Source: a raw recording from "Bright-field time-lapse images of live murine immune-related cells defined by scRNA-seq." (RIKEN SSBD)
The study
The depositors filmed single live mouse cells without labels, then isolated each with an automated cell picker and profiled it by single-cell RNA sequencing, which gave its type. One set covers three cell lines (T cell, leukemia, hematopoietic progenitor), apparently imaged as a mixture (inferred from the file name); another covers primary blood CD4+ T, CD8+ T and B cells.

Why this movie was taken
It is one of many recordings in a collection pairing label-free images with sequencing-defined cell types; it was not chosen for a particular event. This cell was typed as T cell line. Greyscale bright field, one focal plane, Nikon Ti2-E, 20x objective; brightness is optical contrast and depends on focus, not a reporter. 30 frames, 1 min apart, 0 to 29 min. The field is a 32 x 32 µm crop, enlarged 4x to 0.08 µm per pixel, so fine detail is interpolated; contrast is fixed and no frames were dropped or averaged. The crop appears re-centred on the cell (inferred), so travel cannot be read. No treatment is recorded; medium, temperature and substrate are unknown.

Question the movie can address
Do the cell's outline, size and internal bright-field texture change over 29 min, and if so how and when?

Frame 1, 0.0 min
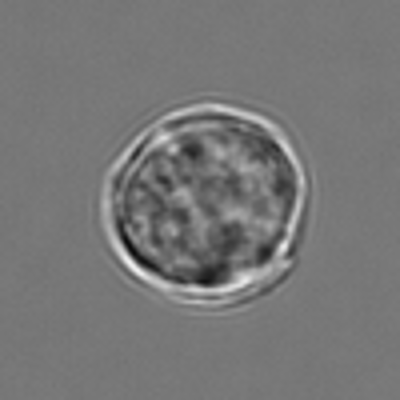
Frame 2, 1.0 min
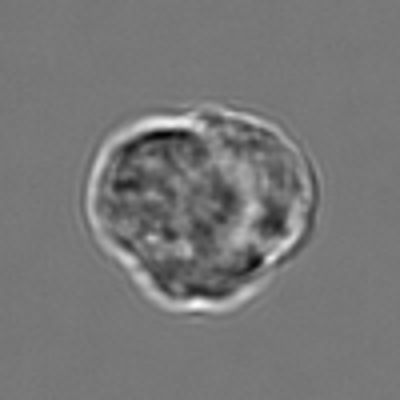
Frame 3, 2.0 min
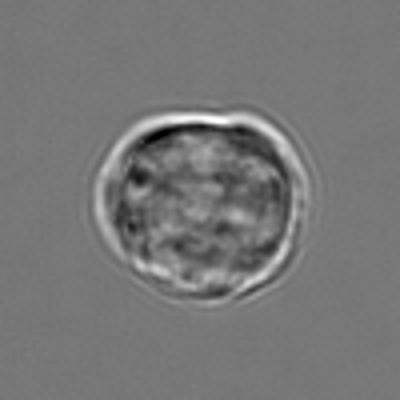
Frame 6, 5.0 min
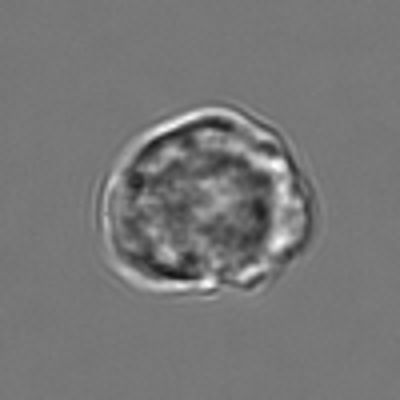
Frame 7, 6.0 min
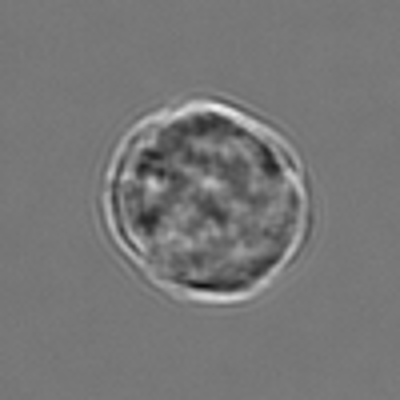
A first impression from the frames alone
Hidden front-rear polarity: ragged membrane recurs at the right or lower right while dark grains recur at the left. Seen: the irregular or multi-contoured margin is mostly right or lower right: a lip at 0 min, uneven lobe at 3, scallops at 5, cap at 13, scalloped skirt at 14, scallops at 18, deep uneven band at 19, skirt at 20 and 27. Small points also mark the right end at 16, 22 and 25 min. Distinct dark grains appear mainly left or upper left (9, 11, 15, 16, 21, 23 and 28 min). Smooth thin crescents occur on both sides, which may have masked the asymmetry. Established: migrating lymphocytes carry a ruffling or blebbing front and an organelle-rich rear. Inference: this cell may hold a weak, lasting polarity under its fast shape cycles, contrary to the final note's 'no lasting polarity'. A ragged left margin at 28 min and a lower-left skirt at 24 min count against it.

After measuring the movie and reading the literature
One T cell keeps grains on one side
In one filmed mouse T cell, fine internal grain was stronger on the left in 26 of 30 frames over half an hour of rapid shape change, but ragged edge on the opposite side was clear in only about nine frames, so a front and rear are not shown.

The first reader proposed that this T cell, though its outline changes every minute, hides a lasting front and rear: ragged membrane at the lower right, dark grains at the left. The tests that would settle a front and rear could not be run: no other plate 6 cell, no travel, no focus series, no labels. Frame-by-frame coupling of rim and grains, which could be run, was not significant when the two were scored from independent images (p=0.125, n=13; p=0.32, n=23).

The grains hold up in this one cell. Fine texture is stronger on the left in 26 of 30 frames, with similar direction in each third. Scored by eye on rotated and mirrored frames, 0 of 23 fall on the right. With only the interior visible among decoys, 13 of 13 scorable frames point left, although 17 frames had nothing to score. The excess is small, about 20%, and coarser or strongest-blob detectors miss it. The same measure recovers a T cell with an obvious left inclusion; three other cells show no left bias and one leans weakly the other way.

The rim is weaker. Two blind scorings put the ragged margin on the right in 22 and 19 of 30 frames. The bias comes from nine frames the first reader had named, 9 of 9 right; the other 21 show none, and those nine were chosen with side known. Automatic roughness shows no direction, outline roughness points to the lower left, and rim brightness is lower on the right in exactly 15 of 30. The first scoring lost the bias after 20 min; the second did not. The rim bias was absent in both T cells used as decoys.

My reading, inferred, is a steady internal layout: grainy cytoplasm at the left beside a probable eccentric nucleus. Such layout is ordinary; in resting lymphocytes the centrosome is tethered to the nucleus. Published front-rear polarity in T lines follows chemokine, with elongation and one-sided F-actin, and swimming cells can repeat waves on one side without stable polarity. Some pairings favour a link (p=0.008; p=0.02), but opposition of grain and dim rim also appears in three of five other cells, one of them round. Focus tilt or oblique light remains possible, since other movies have lasting directions of their own. Enlargement treats both sides alike and nothing was averaged, but a single focal plane could produce a side bias.

The record reports none of this, and no paper for the dataset was found. Nearest opened work is PMC12457651; what is left is one more cell with a lasting internal asymmetry.

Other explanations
1. Focus tilt or oblique light (about 20%): the left nearer focus would look finer in every frame. For: other movies have their own lasting rim or shading directions (plate12_36 rim R=0.88, plate9_32 rim R=0.51); a constant direction is what a fixed tilt predicts; this movie's rim is bright top and bottom, dim left and right. Against: no direction common to all movies; grains are discrete spots; background left-right difference is about 1 grey level or less. Not excluded without a plate 6 control.

2. True weak front-rear polarity (about 12%). For: mean rim and grain directions differ by about 150 deg; blind rim against automatic grain circular correlation 0.48, p=0.008; blind rim against disc grains 0.64, p=0.02, n=13. Against: independent strip and disc scorings 0.46, p=0.125 (n=13); strip rim against first-sheet grains 0.21, p=0.32 and both first-sheet scorings 0.25, p=0.24 (n=23); 21 of 30 frames have no rim bias; the automatic rim-grain opposition (cos -0.44, p=0.001) is also present at p<=0.011 in three of five other cells, including a round progenitor, so it may be geometric.

3. Reader selection or noise (about 8% for the whole). Unlikely for the grains; substantial for the rim, since the nine frames were chosen with side known.

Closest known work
Nearest opened: PMC12457651 (selected passages). In CEM T cells given CXCL12, centrosome position sets the polarity axis; unstimulated cells stay round (~0.85). Same: T-cell line, an internal landmark tied to an axis. Differs: labelled, VCAM-1 substrate, chemokine; actin opens preferentially near the centrosome. Left as new here: only that one unlabelled, deforming cell of a T line kept a grain-rich side for 29 min.

PMC2808253 (selected passages): migrating CCRF-CEM T cells have a lamellipodium in front and MTOC behind the nucleus; before CXCL12 F-actin is not polarised. Same: the scheme invoked. Differs: stimulated, labelled, migrating.

PMC4802043 (selected passages): in resting lymphocytes, studied in B cells, centrosomal F-actin tethers centrosome to nucleus. Same: internal layout without migration. Differs: no grains or persistence measured.

PMC12148041 (selected passages): swimming Drosophila fat body cells, stochastic waves sometimes repeating on one side. Same: deformation without stable polarity. Differs: species, size, labels.

PMC7028084 (selected passages): blebbing motility in Arp3-depleted mouse CTLs. Differs: knockdown, migrating.

PMC3305346 (not opened, abstract): front-to-back curvature waves in non-adherent Dictyostelium.

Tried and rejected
Repeated frames: none. Left-right rim brightness: 15/30, no bias. Contour counting: biased in most movies, not discriminating. Coarse or strongest-blob grain detectors: no bias. Automatic rim-grain opposition: also in control cells, not used. First blind sheet: leak possible, so a second was made with outline removed and decoys. Loss of rim bias after 20 min: in the first scoring only, not claimed. Odd/even alternation of eccentricity (0.36/0.53), in this movie only: a separate point, possibly aliased, not pursued.

Data handling: 4x bicubic enlargement and fixed contrast treat left and right alike, so should not create a side bias, but they limit what grain size means; no averaging or projection was used. A single focal plane could create it. Re-centring removes travel. Excerpting matters for the rim: the nine frames carry the bias.

